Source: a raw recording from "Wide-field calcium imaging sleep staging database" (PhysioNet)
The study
A collection of GCaMP recordings from 12 mice at 16.81 Hz, which the authors scored in 10 s epochs as wake, NREM sleep, REM sleep or artefact.

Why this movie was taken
It is one recording of many, made for sleep staging; this minute of mouse Ms12 was picked to hold a change of state if there was one, not for what it shows, and may be uneventful. The authors scored 0-30 s as REM sleep and 30-60 s as awake, one label per 10 s. No stimulus is mentioned. Single panel: live widefield calcium imaging of the whole dorsal cortex, front apparently up, outside the brain black. Grey reports GCaMP signal as processed by the authors: mid-grey baseline, white +6.6%, black -6.6%, one contrast for the whole movie, not comparable with other movies. 504 frames cover 60 s, each the mean of 2 (about 8.4 per s); enlarged 4-fold, scale not recorded. Single cells are not resolved. The whole-brain mean appears to have been removed, so shared slow waves are hidden and regions can look opposed. The exact GCaMP line is not given.
Question the movie can be used to ask: does the spatial pattern or timing of cortical calcium signal differ between the scored states, and if so where and when?

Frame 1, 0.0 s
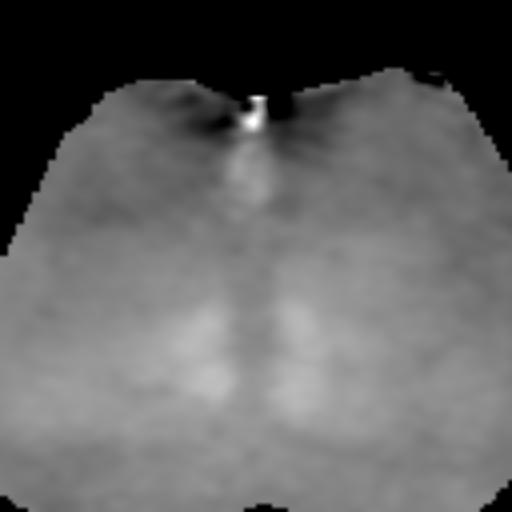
The dorsal cortex of a living mouse is filmed through the skull, frontal and motor areas in front, somatosensory areas at the sides, and retrosplenial and visual areas behind. GCaMP fluorescence rises as calcium enters active neurons, so each point sums spiking and synaptic input from many cells and processes. The callosum and shared thalamic and neuromodulatory drive usually keep the two hemispheres matched. In REM sleep, cholinergic drive stays high while noradrenaline and serotonin neurons fall nearly silent; at waking these return, and sensory and motor drive resumes. The minute tests whether cortical activity is redistributed across that change.

The authors score this moment as REM. Paired patches on either side of the posterior midline, probably retrosplenial cortex, stand above the rest of the brain, while frontal and anterolateral cortex is slightly below. Other imaging studies report strong retrosplenial activity in REM, so the pattern fits, though one frame cannot establish it. With the global mean removed, frontal cortex may be only less active than average, not suppressed. The less bright strip between the patches probably reflects the sagittal sinus covering cortex. The extreme signals at the frontal midline tip are more likely vascular or edge effects than neuronal firing.

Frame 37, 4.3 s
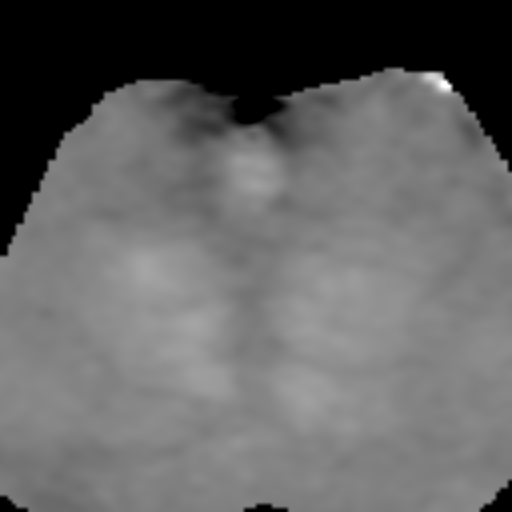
Within the scored REM period, the retrosplenial lead over the rest of cortex weakens, recovers and weakens again, so this activity waxes and wanes over seconds instead of holding steady. The paired medial patches fall to about half their strength near 1.0 s, rebound to their highest level by about 2.4 s, then decline, while the raised signal broadens forward and sideways into probable medial somatosensory and parietal cortex. Somatosensory signal peaks near 3.2 s, later than retrosplenial. By 4.3 s the retrosplenial patches have faded, a weak focus remains farther forward in one hemisphere, and frontal cortex has moved closer to the brain mean. Retrosplenial cortex connects with these neighbours, so drive may be passing between them, but separate inputs rising and falling at different times would look similar. Because the mean is removed, the frontal change could partly mirror the posterior decline.

Thin dark lines cross the active territory around 2.9–3.6 s, probably surface vessels whose changing blood volume absorbs fluorescence. Some of the slow fading could therefore be haemodynamic. Nothing here suggests that the animal has left REM.

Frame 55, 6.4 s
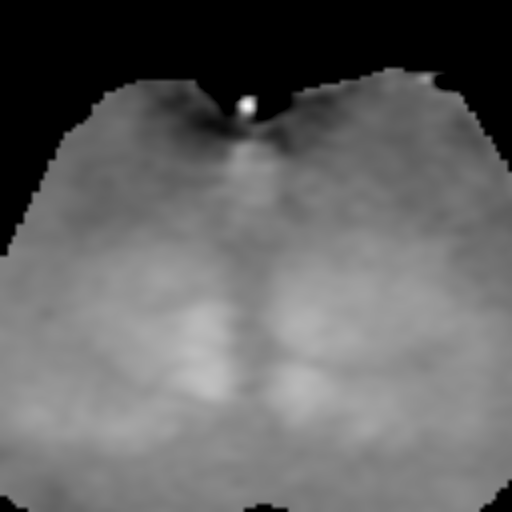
Retrosplenial cortex becomes relatively active again, still within scored REM, which supports the idea that its engagement comes in bouts. The cortex is nearly uniform at 5.0 s. The paired medial patches then strengthen from about 5.4 s and stand out clearly by 6.1–6.4 s, stronger in one hemisphere at 6.1 s and more evenly matched at 6.4 s. This time probable parietal and medial somatosensory cortex rises with them, and a band of posterolateral cortex, probably visual or neighbouring association areas, joins on both sides. Such bilateral recruitment suggests shared thalamic or cholinergic drive, or callosal and corticocortical coupling; the frames cannot separate these.

Frontal and anterolateral cortex falls below the mean as posterior cortex rises, so the front–back contrast returns. Mean removal could produce much of that opposition without any frontal inhibition. The rise over about a second suits a change in population calcium activity, although blood-volume changes may still contribute.

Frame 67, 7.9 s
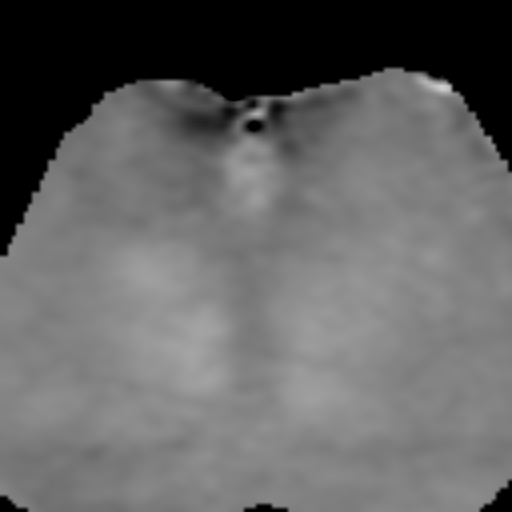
The second posterior bout moves forward and then subsides, still within scored REM. As retrosplenial cortex begins to decline, a compact focus in one hemisphere, probably medial somatosensory cortex near the hindlimb and trunk areas or adjoining parietal cortex, strengthens by 6.7 s and stays clear at 6.9 s, with a broader, weaker counterpart opposite. That onset, within about 0.3 s, is quicker than most blood-volume changes, so it probably reflects a local burst of neuronal activity. Its fading over the next second would combine falling activity with the slow calcium decay of GCaMP.

The posterolateral band fades early, and the medial patches linger weakly to 7.9 s, more visibly in the hemisphere with the focus. Frontal cortex returns toward the mean, as mean removal would predict. The forward shift resembles the earlier bout, suggesting a recurring retrosplenial–parietal–somatosensory sequence, though two examples are few. A REM twitch could supply such one-sided sensory input, but no movement record tests this.

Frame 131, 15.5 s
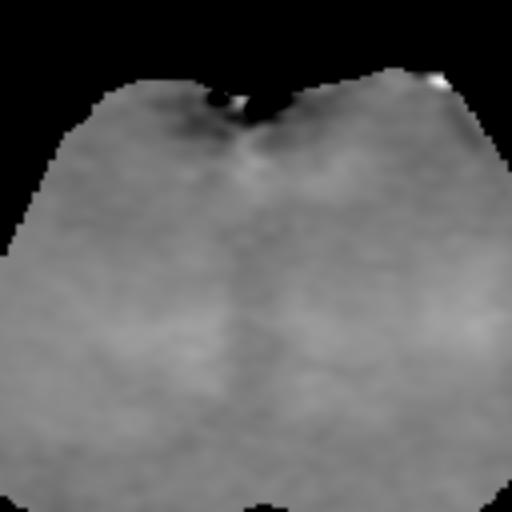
Still within scored REM, paired frontal regions become active for the first time in the movie, unequally on the two sides. The interval opens with another retrosplenial bout, stronger in one hemisphere at 9.2 s, more clearly bilateral at 10.4 s with frontal cortex below the mean, and almost gone by 11.7 s. Two frontal patches, probably secondary motor cortex, emerge from about 11.5 s and peak near 14.0 s at about 1.5% on one side and 0.8% on the other; the weaker one is gone by 15 s, while the stronger persists at a lower level. Subtracting a shared mean should not create such compact patches, so frontal cortex is probably genuinely recruited, with callosal or thalamic drive matching the sides only in part.

A half-second burst at 12.6–13.0 s engages somatosensory, parietal and retrosplenial cortex on both sides, somatosensory slightly ahead of retrosplenial, so the forward order suggested earlier is not obligatory. From about 13.2 s a lateral focus, probably somatosensory and perhaps barrel cortex, stands out on the side of the stronger frontal patch. Internally generated motor activity or a twitch with sensory feedback could link these, but no movement is recorded.

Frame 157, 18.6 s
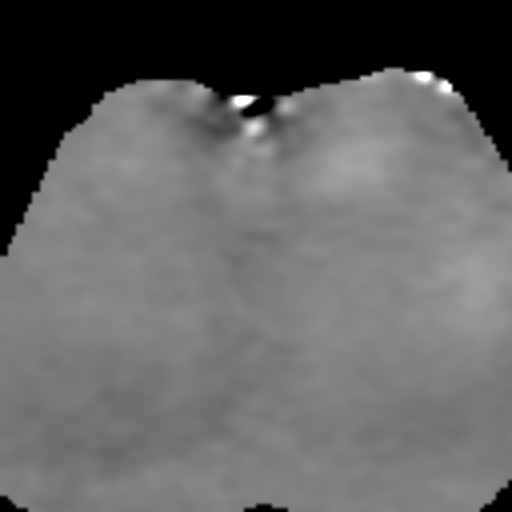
Still within scored REM, the balance of cortical activity shifts forward: visual cortex drops below the brain mean and retrosplenial cortex sinks to it, while frontal patches, probably secondary motor cortex, strengthen, mainly on one side. The medial posterior patches, still raised at 15.5 s, are largely gone by 16.6 s, and a broad posterior band is below the mean from about 17 s. The stronger frontal patch averages about 0.9% through 16–17.8 s and reaches 1.3–1.5% at 18.0–18.6 s, when its counterpart opposite has risen to about 0.8%. REM therefore does not keep retrosplenial cortex continuously in the lead. Mean removal could exaggerate the posterior fall, but would not create a compact, unequal pair.

The lateral, probably somatosensory focus on the side of the stronger patch peaks around 15.5–17 s and is still clear at 18.5 s, so it has lasted about five seconds. That is far too long for a single brief twitch; repeated input, sustained motor–somatosensory coupling or slower blood-volume change fits better. The raised patch at the frontal midline lies beside unstable vascular or edge signals, so its neuronal origin is doubtful.

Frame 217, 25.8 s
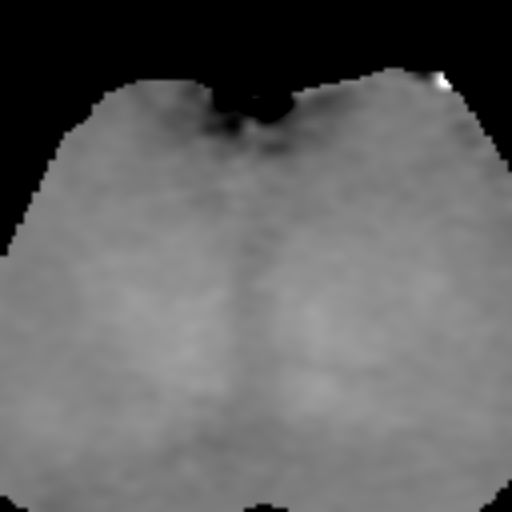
Still within scored REM, frontal cortex becomes active broadly on both sides before relative activity moves back toward posterior cortex. From about 18.9 s the one-sided secondary motor patch gives way to an elevation over frontal and frontolateral cortex of both hemispheres, about 1% and nearly matched until 22 s. Retrosplenial cortex stays slightly below the mean until about 22 s, then rises weakly on both sides at 22.5–23 s before sinking back; visual cortex stays low for longer in one hemisphere, to about 25 s. The elevation then lies mainly over probable somatosensory cortex, and by 24.6 s a more medial focus, perhaps hindlimb–trunk or parietal cortex, is clearer in one hemisphere. At 25.8 s paired parietal and retrosplenial regions are raised again and frontal cortex has fallen.

This reverses the forward order suggested earlier, so that order is not a fixed REM sequence. Shifting thalamic or cholinergic drive could favour successive regions, as could corticocortical coupling, and nothing here establishes a travelling wave. The slow pace also leaves room for blood-volume change, which probably contributes to the darker midline strip over the sagittal sinus. The return of the posterior pattern gives no sign of early waking.

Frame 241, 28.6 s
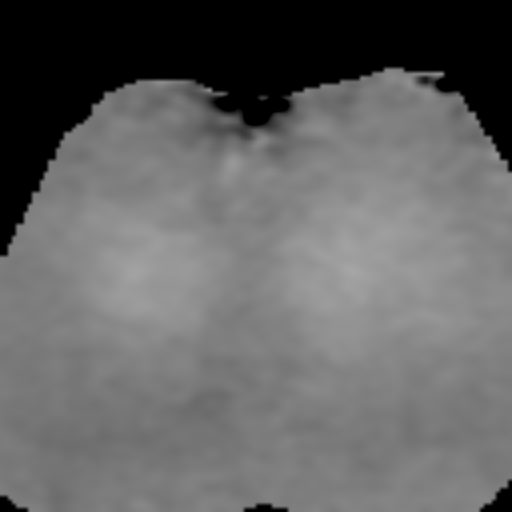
Retrosplenial cortex completes another bout, and relative activity then shifts forward into sensorimotor cortex, still within scored REM. Through about 27.2 s the paired medial patches stay raised and a posterolateral band, probably visual or neighbouring association cortex, joins them, while frontal cortex lies below the mean. The posterior signal weakens from about 27.6 s. Between 28.1 and 28.6 s broad, nearly matched patches rise to about 1.5% over probable somatosensory cortex, perhaps limb areas with adjoining motor cortex, as posterior cortex falls to the mean or just below it.

This again resembles the retrosplenial-to-somatosensory order, so that order recurs even though it is not obligatory. Callosal coupling or shared thalamic drive could match the two sides; mean removal may deepen the posterior fall. A twitch or early arousal could also engage sensorimotor cortex, and a 10 s score could miss a brief arousal. Similar forward shifts occurred well inside REM, so this pattern alone cannot show whether the mouse is waking, and no displacement of the brain accompanies it yet. The midline frontal elevation remains doubtful beside the unstable edge.

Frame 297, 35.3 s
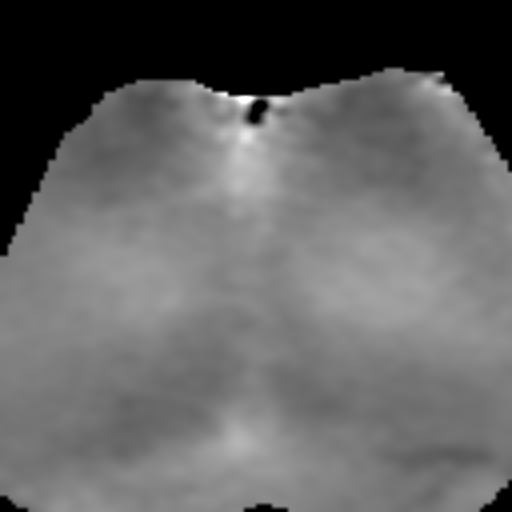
Sensorimotor cortex holds its relative lead across the scored REM-to-wake boundary at 30 s, and signs of brain movement begin just before it, so the mouse probably started to wake and move at about 29 s. The paired, probably somatosensory patches stay about 1–2% above the mean from 28.6 to 35.3 s, while retrosplenial cortex slips gradually below it, medial visual cortex lies below it, and lateral frontal cortex falls from about 29 s. The frontal and posterior midline brightens together at 28.9 s, again at 30.6–30.8 s and at 35.1–35.3 s. Such jumps, within 0.1–0.3 s and at both ends of the brain, are too fast for blood volume and fit brief displacement during body movement; thin lines at 32.0–33.0 s suggest the same.

The somatosensory rise leads the first jump by about half a second, so it is not simply feedback from that movement; arousal, motor preparation or a smaller movement could have driven it first. Sensory feedback and returning noradrenaline could then sustain it, but neither was recorded. Arterioles constrict within seconds of waking from REM (PMC7758068), so the slower drifts may be partly haemodynamic.

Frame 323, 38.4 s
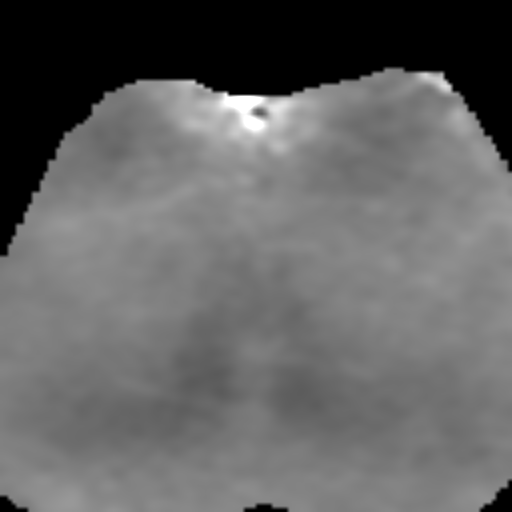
Sensorimotor cortex loses its focal lead as the signs of brain movement subside, yet retrosplenial cortex does not take over as it did during REM. The paired, probably somatosensory patches stay clear to about 36.4 s, then fade over one to two seconds into a weak, broad elevation. The midline jumps that probably mark movement continue to 35.4 s, return more weakly at 36.9–37.0 s and then stop, so waning movement and sensory input could explain the fade, although no behaviour was recorded. Meanwhile, paired retrosplenial and neighbouring medial visual regions fall further below the mean, to about −1% at 38.4 s. This fits scored wake, with the region that led the REM bouts now relatively quiet. Mean removal leaves that fall relative, and haemodynamic change could contribute.

The posterior midline strip now stays nearer the mean than the retrosplenial cortex beside it, the reverse of REM. The sinus probably shields it from cortical swings in both directions. Signal beside the frontal tip climbs from near the mean to about 1–2% by 38.4 s, too close to the unstable edge to assign to neurons.

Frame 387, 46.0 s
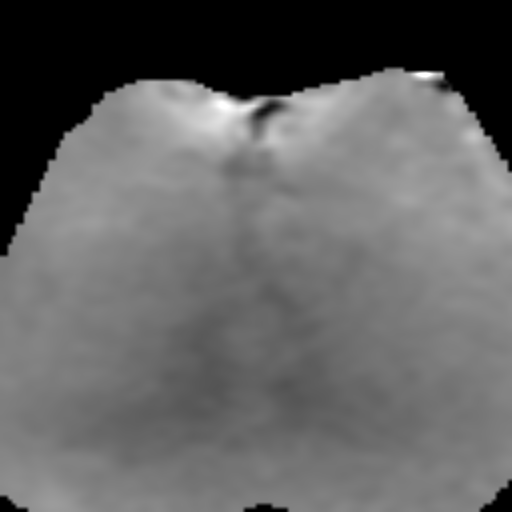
Retrosplenial cortex stays relatively quiet well into scored wake, so its withdrawal now looks sustained. The paired retrosplenial and neighbouring medial visual regions lie below the mean throughout 38.4 to 46.0 s, most deeply around 43.5–44.3 s at about −2%, with no bout between. Retrosplenial cortex has not risen above the mean since about 29 s, whereas its clear low during REM near 18–22 s lasted about four seconds. No midline jump of the kind that suggested movement appears here, so the mouse is probably awake but still, and continuing movement is not needed to keep this region low.

The pattern also reorganises slowly. Paired patches at the frontal pole grow from about 1–2% to 3%, the strongest rise in cortex at this point. By 44.7–46.0 s the low territory reaches forward into probable medial somatosensory and parietal cortex, while anterolateral frontal cortex, below the mean until about 42–43 s, rises to or slightly above it. Motor cortex is more active in wake than REM in other mice (PMC9653484), so frontal recruitment is plausible. But the patches adjoin the unstable tip and climb over seconds, so falling blood volume may contribute, and mean removal makes some opposition unavoidable. The midline strip also darkens by 46.0 s, probably from sinus or vessel changes.

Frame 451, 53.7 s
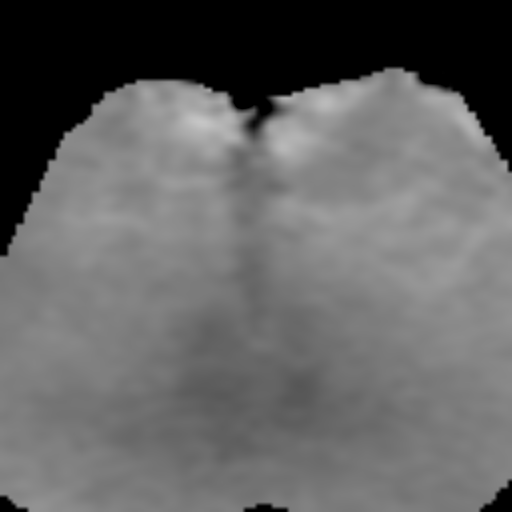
Retrosplenial cortex stays relatively quiet through nearly eight more seconds of scored wake, but the surrounding low territory contracts. Paired retrosplenial and neighbouring medial visual areas lie below the mean throughout, near −2% at 48.5 s and easing to about −1.4% by 53.7 s. The forward extension into probable medial somatosensory and parietal cortex recedes after 48.5 s, earlier in one hemisphere, and by 53.7 s sensorimotor cortex is near or slightly above the mean. In that same hemisphere, lateral and probably somatosensory cortex rises by about 1% at 47.1, 50.6 and 51.3 s, each for only 0.2–0.4 s. Such brief, repeated, local rises suggest bursts of sensory or motor-related activity, perhaps from whisker or face movement, more than blood volume, but no behaviour is recorded. Mean removal and blood volume could contribute to the slower recovery.

The midline strip from frontal to mid-cortex darkens by 53.7 s beside near-mean cortex. The sinus shielding I suggested earlier cannot explain that; greater venous blood volume or slight brain displacement is likelier. Paired frontal-pole patches weaken from about 3% to 2%, and the unstable tip beside them leaves their neuronal origin doubtful.

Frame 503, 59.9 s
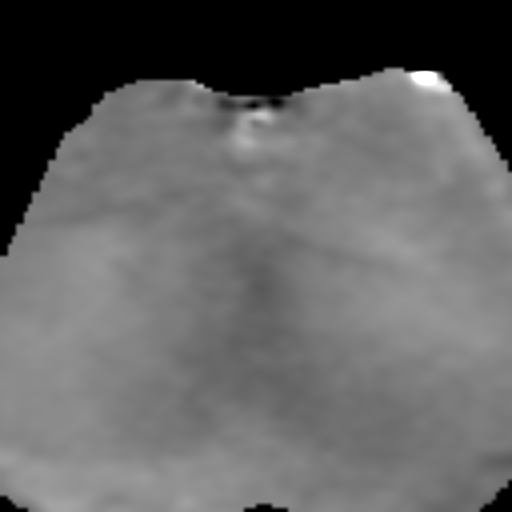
Somatosensory cortex is engaged twice late in scored wake, on opposite sides, while retrosplenial cortex stays relatively quiet and shows none of its REM-like bouts. First a broad band of sensorimotor cortex in one hemisphere rises from about 54.8 s, peaks near 1.6% at 55.4 s and fades over about a second. Then, at 58.6–58.9 s, a lateral focus, perhaps barrel or forelimb cortex, rises to about 2% in the other hemisphere for less than half a second, before a broad, weak bilateral elevation at 59.9 s. The low territory centres farther forward along the midline by then, where cortex and sinus are hard to separate.

From about 57.5 s the frontal and posterior midline brightens and darkens together several times, reversing within 0.2–0.5 s. Blood volume cannot change so fast; as near 28.9–30.8 and 35.3 s, brain displacement during body movement fits, and the saturated frontolateral rim is probably an edge effect. The second focus falls inside this burst, so movement or touch probably drove it, although displacement could distort its size.

Over the minute, retrosplenial bouts recur in REM and none appears after about 29 s. One transition with the mean removed cannot make this a rule.

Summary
Dorsal cortex redistributes its activity as thalamic, neuromodulatory and corticocortical drive change, and GCaMP reports this as regional calcium relative to the brain mean. During scored REM, retrosplenial cortex on both sides became active in bouts (peaks near 0, 2.4, 6.3, 9.5–10.4 and 26–27.3 s), often with parietal, medial somatosensory or posterolateral cortex. Activity sometimes then appeared farther forward, but the order was not fixed. Probable secondary motor cortex rose unequally on the two sides from about 11.5 to 18.6 s, then frontal cortex rose broadly on both sides to 22 s while posterior cortex was low. From 28.3 s probable somatosensory cortex took the lead and held it to about 36.4 s, and signs of brain movement began at 28.9 s. Retrosplenial cortex then stayed low through scored wake, most deeply around 43.5–48.5 s. Somatosensory cortex was engaged again at 55.4 s and, amid renewed movement, at 58.8 s. Returning noradrenaline and sensory input probably contributed, but neither was measured.

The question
Partly. The pattern differs between states: retrosplenial cortex is repeatedly above the mean in REM and below it throughout wake, with somatosensory cortex relatively higher early and late in wake. Timing also differs: posterior cortex alternates over seconds in REM but stays low, without bouts, in wake. The difference is not a single step. Retrosplenial ten-second averages already fall within REM (about +1.6, +0.6, +0.2%) before wake (−0.6, −1.6, −1.4%), so slow drift or blood volume may add to it. The change of lead and the first signs of movement come at 28.3–28.9 s, before the scored boundary; 10 s scoring cannot place waking more precisely. REM also contained a retrosplenial low of about four seconds, so single frames do not identify state. In one other mouse, posterior cortex was also high in scored REM and low late in wake, but crossed over about ten seconds after scored waking. Mean removal and so few transitions prevent a general conclusion.

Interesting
1. Sensorimotor cortex takes the lead about 1.7 s before the scored boundary and half a second before the first sign of brain movement. This could be cortical arousal before movement, an unseen smaller movement or a REM twitch. I am fairly sure of the order, but not of its cause. Aligning many transitions to continuous EEG, EMG and video would test it.

2. Frontal motor cortex becomes active within REM (11.5–18.6 s), more on one side, with a lateral focus in the same hemisphere lasting about five seconds. This could reflect internally generated motor commands or repeated twitch feedback. I am fairly sure of the patches, less of their areas. Whisker and limb video with atlas registration, then blocking sensory feedback, would separate these.

3. The frontal and posterior midline flashes together near 28.9–30.8, 35.3 and 57.5–60 s, within fractions of a second. Brain displacement during body movement explains this better than blood volume; similar flashes occur in an awake minute of this mouse and not in its NREM-to-REM minute. The slow rise at the frontal pole (38–46 s) is less certain: falling blood volume or motor cortex activity. Simultaneous haemoglobin reflectance, a calcium-insensitive fluorophore and video would test both.

